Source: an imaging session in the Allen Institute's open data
# Somatostatin cells in one mouse's visual cortex hold back when a picture is new

A mouse sees a photograph for the first time in its life. The picture flashes a few dozen times, and an inhibitory neuron in its primary visual cortex barely stirs. Other pictures intervene. When the first one comes back, usually within a few minutes, the same neuron often responds vigorously. Averaged over eight new pictures, its response on the second encounter is seven times its response on the first.

That neuron is the extreme case among nine somatostatin (Sst) cells recorded during one mouse's first hour with a new set of images. Its neighbours lean the same way, and the group keeps changing after those opening minutes. At least one cell acquires a new preferred picture, and as the mouse loses interest nearly all become sensitive to breaks in the rhythm of the flashes. Their average response changes little over the hour and hides all of this.

## The circuit and the experiment

From other work, Sst cells are known to pool excitation from nearby pyramidal neurons and to return inhibition, mainly onto dendrites. The excitatory synapses onto them strengthen during repeated firing, so sustained input recruits them best. They are themselves inhibited by interneurons that express vasoactive intestinal peptide (VIP). An Sst cell's activity therefore reflects both local excitation and how firmly VIP cells are holding it down. Only Sst cells were recorded here, so every statement about their inputs is an inference.

The cells lay in one plane 275 micrometres deep, in about lower layer 2/3, in a 160-day-old male, head-fixed on a running disc. They carried the calcium indicator GCaMP6f and were imaged 31 times a second. A "response" below is the rise in fluorescence after a flash, as a percentage of resting brightness. The cells are called A to I.

The mouse had learned to lick for water when a repeating picture changed. Pictures appeared for 250 ms every 750 ms, and occasionally a flash was omitted. On this day all eight pictures were new. An "encounter" means one unbroken series of flashes of the same picture. Five minutes of grey screen came before and after the hour-long task, and ten showings of a 30-second film ended the session. The mouse reported 51 of 90 changes in the first half hour and only 2 of 175 in the second. Growing familiarity and fading motivation therefore overlap.

Eight cells, A to H, followed the flashes clearly and are called the visual cells here. Their signals began to rise 70 to 120 ms after picture onset and peaked near 300 ms, with best-picture responses of 6 to 48%. They had five different favourite pictures among them, and their preferences were nearly unrelated (mean correlation 0.07). A single flash's pattern across the nine cells identified the picture 59% of the time in held-out encounters, against 12.5% by chance. These cells do not all report one common average of local activity.

## The first encounter with a picture is the weakest

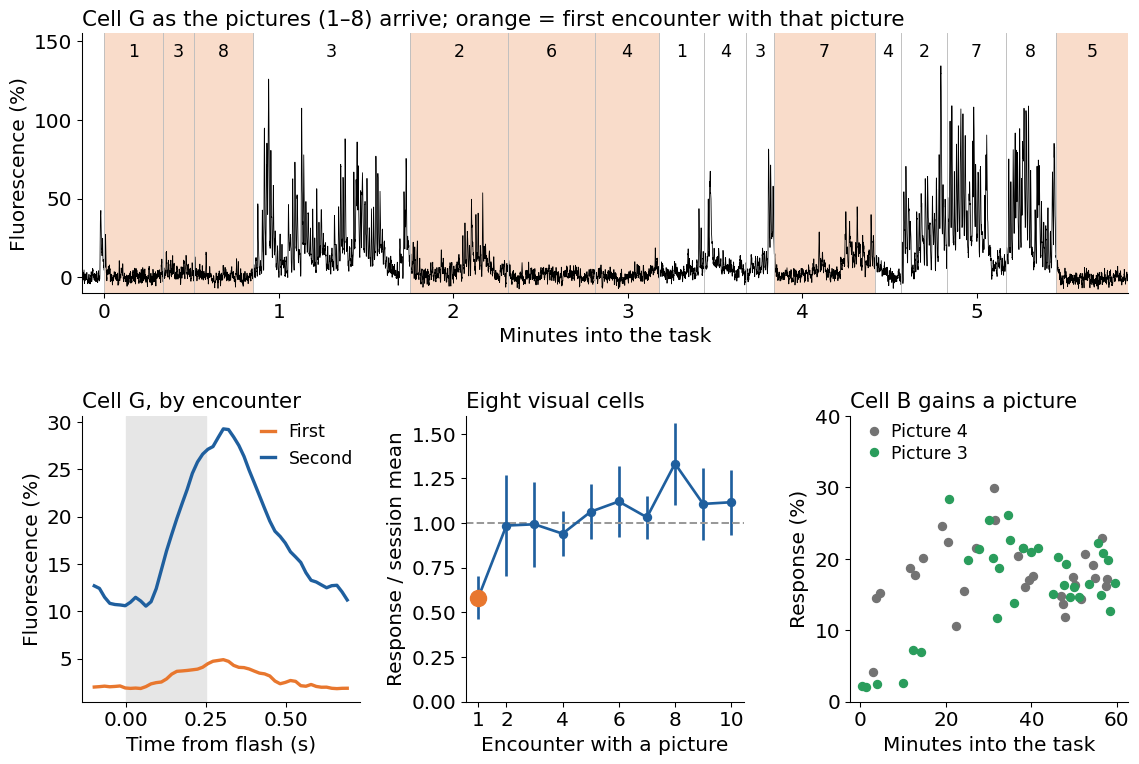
During first encounters, which lasted 14 to 45 flashes, the visual cells responded at 58% of their session average. On second encounters they were already at 99%, and they stayed near or somewhat above that level (lower middle panel). All eight cells were weaker the first time than the second, by between 15% and 86%, though only C and G reliably so on their own.

Cell G, the most strongly driven cell in the task, showed the effect most sharply (top and lower left panels). Its response averaged 2.3% on first encounters and 16% on second encounters, and it rose for all eight pictures (p = 0.008), with four supplying most of the rise. For picture 7 it went from 2% to 28% in encounters a minute apart, but was back near zero on the third. Continued flashing did little to release it: beyond the twelfth flash of a first encounter it still averaged only 2.8%. The large response generally appeared after the picture had gone away and returned.

A general warming-up to the task explains this poorly, because new and returning pictures were interleaved. Within the first six minutes, new pictures drew 55% of the response they would later command, while returning pictures drew 109%. The difference survived allowance for elapsed time (p = 0.01, or about 0.05 when weak and strong cells count equally). Nor was running responsible. With the mouse standing still, cell G went from 3% to 18%.

The evidence is limited by there being only eight first encounters. Across the population, seven of the eight pictures drew less than on their next four encounters together (p = 0.016), but the difference from the second alone was not reliable (p = 0.11). Without cell G, first encounters drew 65% of the session average.

Other work suggests a mechanism. In this task, novel pictures drive VIP cells and familiar pictures suppress them (Garrett and colleagues, 2020, eLife). Sst cells in layer 4 also grow more active as a grating becomes familiar over days (Hayden and colleagues, 2021, Journal of Neuroscience). This session suggests that part of such a shift needs only one exposure lasting tens of seconds. My guess is that a new picture provokes VIP firing that holds Sst cells down, briefly freeing pyramidal dendrites from inhibition when there is most to learn.

## Preferences move through the hour, partly with the eyes

Cell B began with a strong response to picture 4 and almost none to picture 3. Around the twentieth minute, picture 3 became just as effective, and it remained so (lower right panel above). Between the first and last 20 minutes, counting only returning pictures and a stationary mouse, the response to picture 3 grew from 3.6% to 17%. The response to picture 4 hardly moved, from 19% to 17%.

Three other cells, C, F and G, each roughly tripled their response to picture 5. Cell D lost about three quarters of its response to picture 8, while its responses overall halved. Six of the eight visual cells changed in a picture-specific way (each p < 0.001), and three of those ended with a different favourite. The focus probably drifted, since resting brightness changed by −16% to +34%, but that should scale a cell's responses to all pictures together.

Eye position is a more serious rival. The mouse's resting gaze shifted during the hour, which would slide each picture across the cells' receptive fields. After allowance for gaze, only two of the six, B and H, still met the same strict standard. Cell B's gain for picture 3 was also intact when early and late flashes were matched for horizontal gaze, whereas cell F's gain for picture 5 shrank to twofold.

Much of this retuning, including the shared gain for picture 5, could thus come from the eyes. Cell B is the best case for a neural change, perhaps in the pyramidal cells that feed it.

## A skipped flash comes to weaken the next one

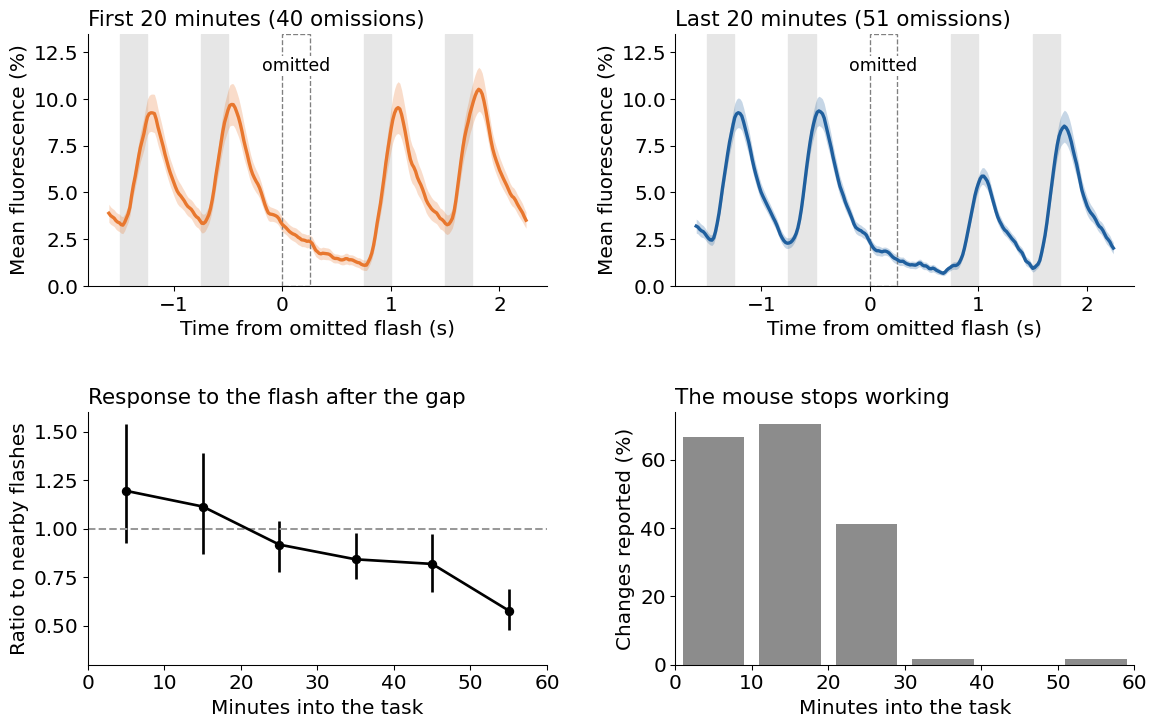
No cell responded to an omission itself. Fluorescence simply kept falling through the gap. What changed over the hour was the response to the picture's return (grey bars mark flashes).

In the first 20 minutes, the flash after a gap drew 1.15 times the response to neighbouring flashes, after allowing for the fading signal from the previous flash. That is indistinguishable from no effect (95% interval 0.96 to 1.37). The ratio fell to 0.88 in the middle 20 minutes and to 0.67 in the last 20 (interval 0.58 to 0.76). Seven of the eight visual cells ended between 0.53 and 0.77, and only cell E escaped. The deficit was gone one flash later.

Ordinary responses did not fade over the same period: they stood at 92% of the session average early and 98% late. Pupil size did not account for the decline, but about half of it went with licking. Early on, the mouse often licked after a gap, and licks came with larger responses. When it was neither running nor licking, the ratio fell only from 0.90 to 0.65 (p = 0.01). Simple fatigue cannot explain the deficit, since a longer rest should allow a larger response.

VIP cells again offer a candidate mechanism. They ramp up through omissions of familiar pictures but do little during omissions of novel ones (Garrett and colleagues, 2020). Such a ramp would peak just as the next picture arrives and would blunt the Sst response to it. If so, the ramp develops within the first hour of acquaintance.

That reading is a guess, because the mouse also stopped working halfway through (lower right panel). In favour of familiarity, the ratio kept falling within the second half hour, when performance was already near zero (rank correlation with time −0.34, p = 0.003). But deepening disengagement could do the same, for instance by making the cells more dependent on synaptic facilitation that decays during the gap.

## Running and picture changes boost some cells and suppress others

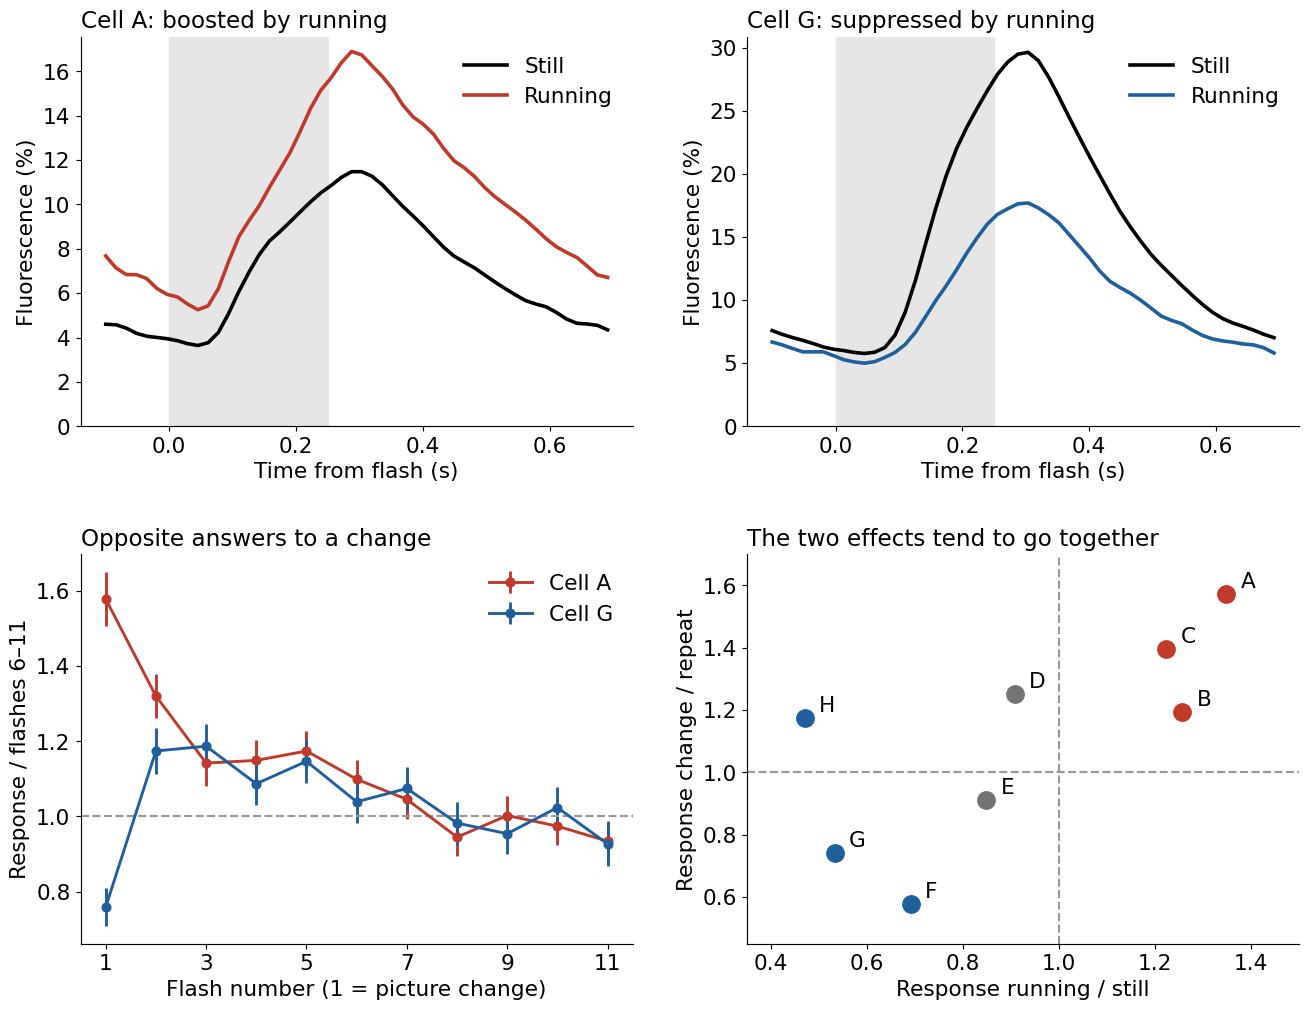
The mouse moved in short, slow bouts, averaging about 4 cm/s. For the same pictures at the same stage of the session, running raised the responses of cells A, B and C by 22 to 35%. It lowered those of F, G and H by 31 to 53%, and left D and E about unchanged. All six effects exceeded chance and kept their sign in both halves of the session.

Only G was truly quietened, however. Although their flash-locked responses fell, F's overall activity was unchanged during running and H's rose by about 40%. When running and standing were compared within single encounters, the effect held for A, B, C and G, was marginal for H and vanished for F.

The boost was concentrated at the start of a bout. Cells A to C responded 54 to 75% more in the first two seconds of running, but only 14 to 28% more later on. Cell G was suppressed by over 40% from the outset and stayed suppressed. A wide pupil in a stationary mouse changed every visual cell's response by less than a fifth, so these effects belong more to movement than to arousal in general. Brightness between flashes shifted by no more than about 2%, which argues against cells moving out of focus.

Picture changes also divided the cells. Across 254 changes, cell A responded 57% more to the changed picture than to its later repeats, and B, C and D responded 19 to 40% more. Cells G and F responded 26% and 42% less. Cell G's dip lasted exactly one flash. Both patterns persisted when the mouse was still and not licking, and no cell distinguished reported from missed changes in the first half hour. Yet the cells were not blind to action: when the stationary mouse licked at an unchanged picture, their responses averaged 38% above those to other flashes of that encounter (133 licks, p < 0.001).

Cells boosted by running tended to be those boosted by a change, but with eight cells and H a clear exception the link is uncertain (rank correlation 0.6 to 0.8, p = 0.1 to 0.02, depending on how responses are measured). Earlier studies found that running generally increases Sst responses to visual stimuli, especially large ones (Pakan and colleagues, 2016, eLife; Dipoppa and colleagues, 2018, Neuron). Others found that Sst cells divide into a majority that weaken during a sustained stimulus and a minority that strengthen (Heintz and colleagues, 2022, Nature Communications).

My guess is that one balance explains both effects. Running and a fresh picture may each increase pyramidal excitation and VIP inhibition together, and an Sst cell would follow whichever input dominates it. Cell G behaves as though VIP input dominates: it is turned down by novelty, by changes and by running. Cell A behaves as though excitation dominates, and it was also the cell least affected by first encounters.

## The cells fluctuate together, but loosely

Within an encounter, flash-to-flash fluctuations were positively correlated in 27 of the 28 pairs of visual cells, and near zero in the other. The mean correlation was 0.14, against at most 0.01 when the records were shifted in time. It was 0.13 when the mouse was still and not licking, and it hardly shrank after allowance for brain motion and pupil size. One common fluctuation carried a quarter of the variance, twice the share expected of independent cells.

The running groups left a faint mark. Correlations averaged 0.19 among A to C and 0.16 among F to H, but 0.09 between the groups. Closer cells also tended to be more correlated, so proximity could produce that pattern without any distinct subtypes. The likely source is overlapping pools of excitatory input. Imaging noise lowers these correlations and shared background glow may raise them: with that glow fully subtracted, the mean was 0.10.

## A film drives most cells far harder than the task does

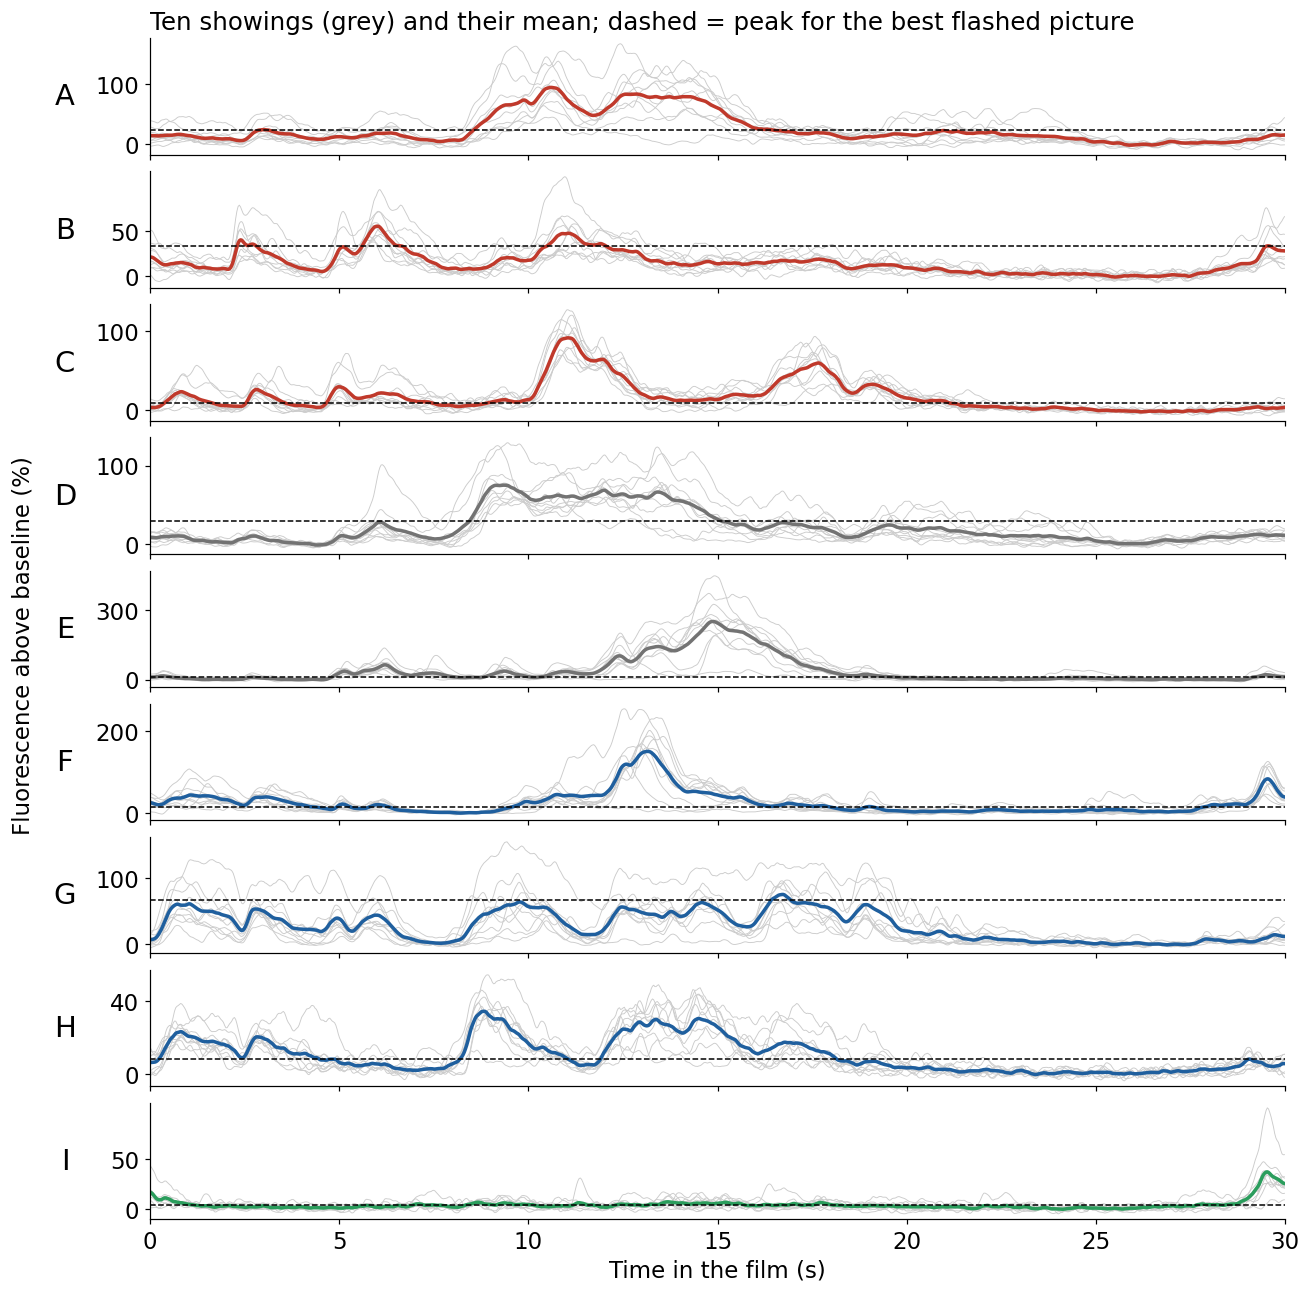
Judged by the task alone, several of these cells would be called weakly responsive. The film shows otherwise. The visual cells averaged 22% above rest during the film and 6% during the task. The median cell's best moment in the film was about four times its peak for its best picture, with the moment chosen and measured on separate showings. The ratio ranged from about 1 in cell G to 23 in cell E, which peaked at 11% for its best picture and about 245% in the film. All nine cells repeated their patterns reliably, with correlations of 0.60 to 0.83 between showings. Unlike first encounters with the pictures, the first showing was the strongest (38%, against 21% afterwards), though the film was probably familiar from earlier sessions.

The cells peaked at different moments but shared a broad envelope. Between seconds 8 and 18 the visual cells averaged 44%, and from second 21 until shortly before the end they averaged 4%. Their signal therefore swung tenfold with the content of the scene. Cells A and D followed almost the same time course (correlation 0.92).

The pupil was about 40% wider during the film than in the task, but arousal alone does not explain the responses. With an equally wide pupil in front of a grey screen, the cells averaged 3%. The pupil was also about equally wide in the film's active and quiet stretches. Arousal could still have amplified the visual drive.

Sustained, moving input probably suits the facilitating synapses onto Sst cells much better than a quarter-second flash does. Calcium also accumulates during long responses, so the ratios may overstate the difference in firing rate. Even so, the task seems to use only a small part of most of these cells' range.

## One cell ignores the pictures and bursts when running begins

Cell I scarcely responded to the flashes, reaching about 1% for its best picture, and it shared almost none of the other cells' fluctuations (correlations of 0.05 or less). It produced just 11 large bursts during the task. Every one peaked within five seconds after the start of a running bout, a window that covered about 7% of the hour. Most bouts passed without a large burst. On the grey screen its activity rose at all six running onsets, on average from 2% to 13%. Among the visual cells only H clearly did likewise, from 2% to 7%.

This looks like a pure movement cell, or a movement artefact, until the film plays. Cell I stayed almost silent for 29 seconds and then burst in the final second on nine of ten showings, reaching about 40% on average. On seven of those nine the mouse was standing still. The cell has a very narrow visual preference as well as a link to movement.

Since running excites it even before a blank screen, it may be a distinct Sst subtype with strong neuromodulatory input. It may not be an Sst cell at all, since this mouse line also labels a small minority of fast-spiking interneurons (Hu and colleagues, 2013, Frontiers in Neural Circuits).

## What this session adds

Nine cells in one mouse cannot give population proportions, and there is no familiar-picture day here for comparison. They do show Sst activity depending on recent history: on a change, on a first encounter and, as familiarity grows and motivation fades, on a skipped flash. Inhibition from VIP cells could account for the dips in all three cases. That idea predicts that silencing VIP cells would restore the response to a never-seen picture, most of all in cells like G that running suppresses.

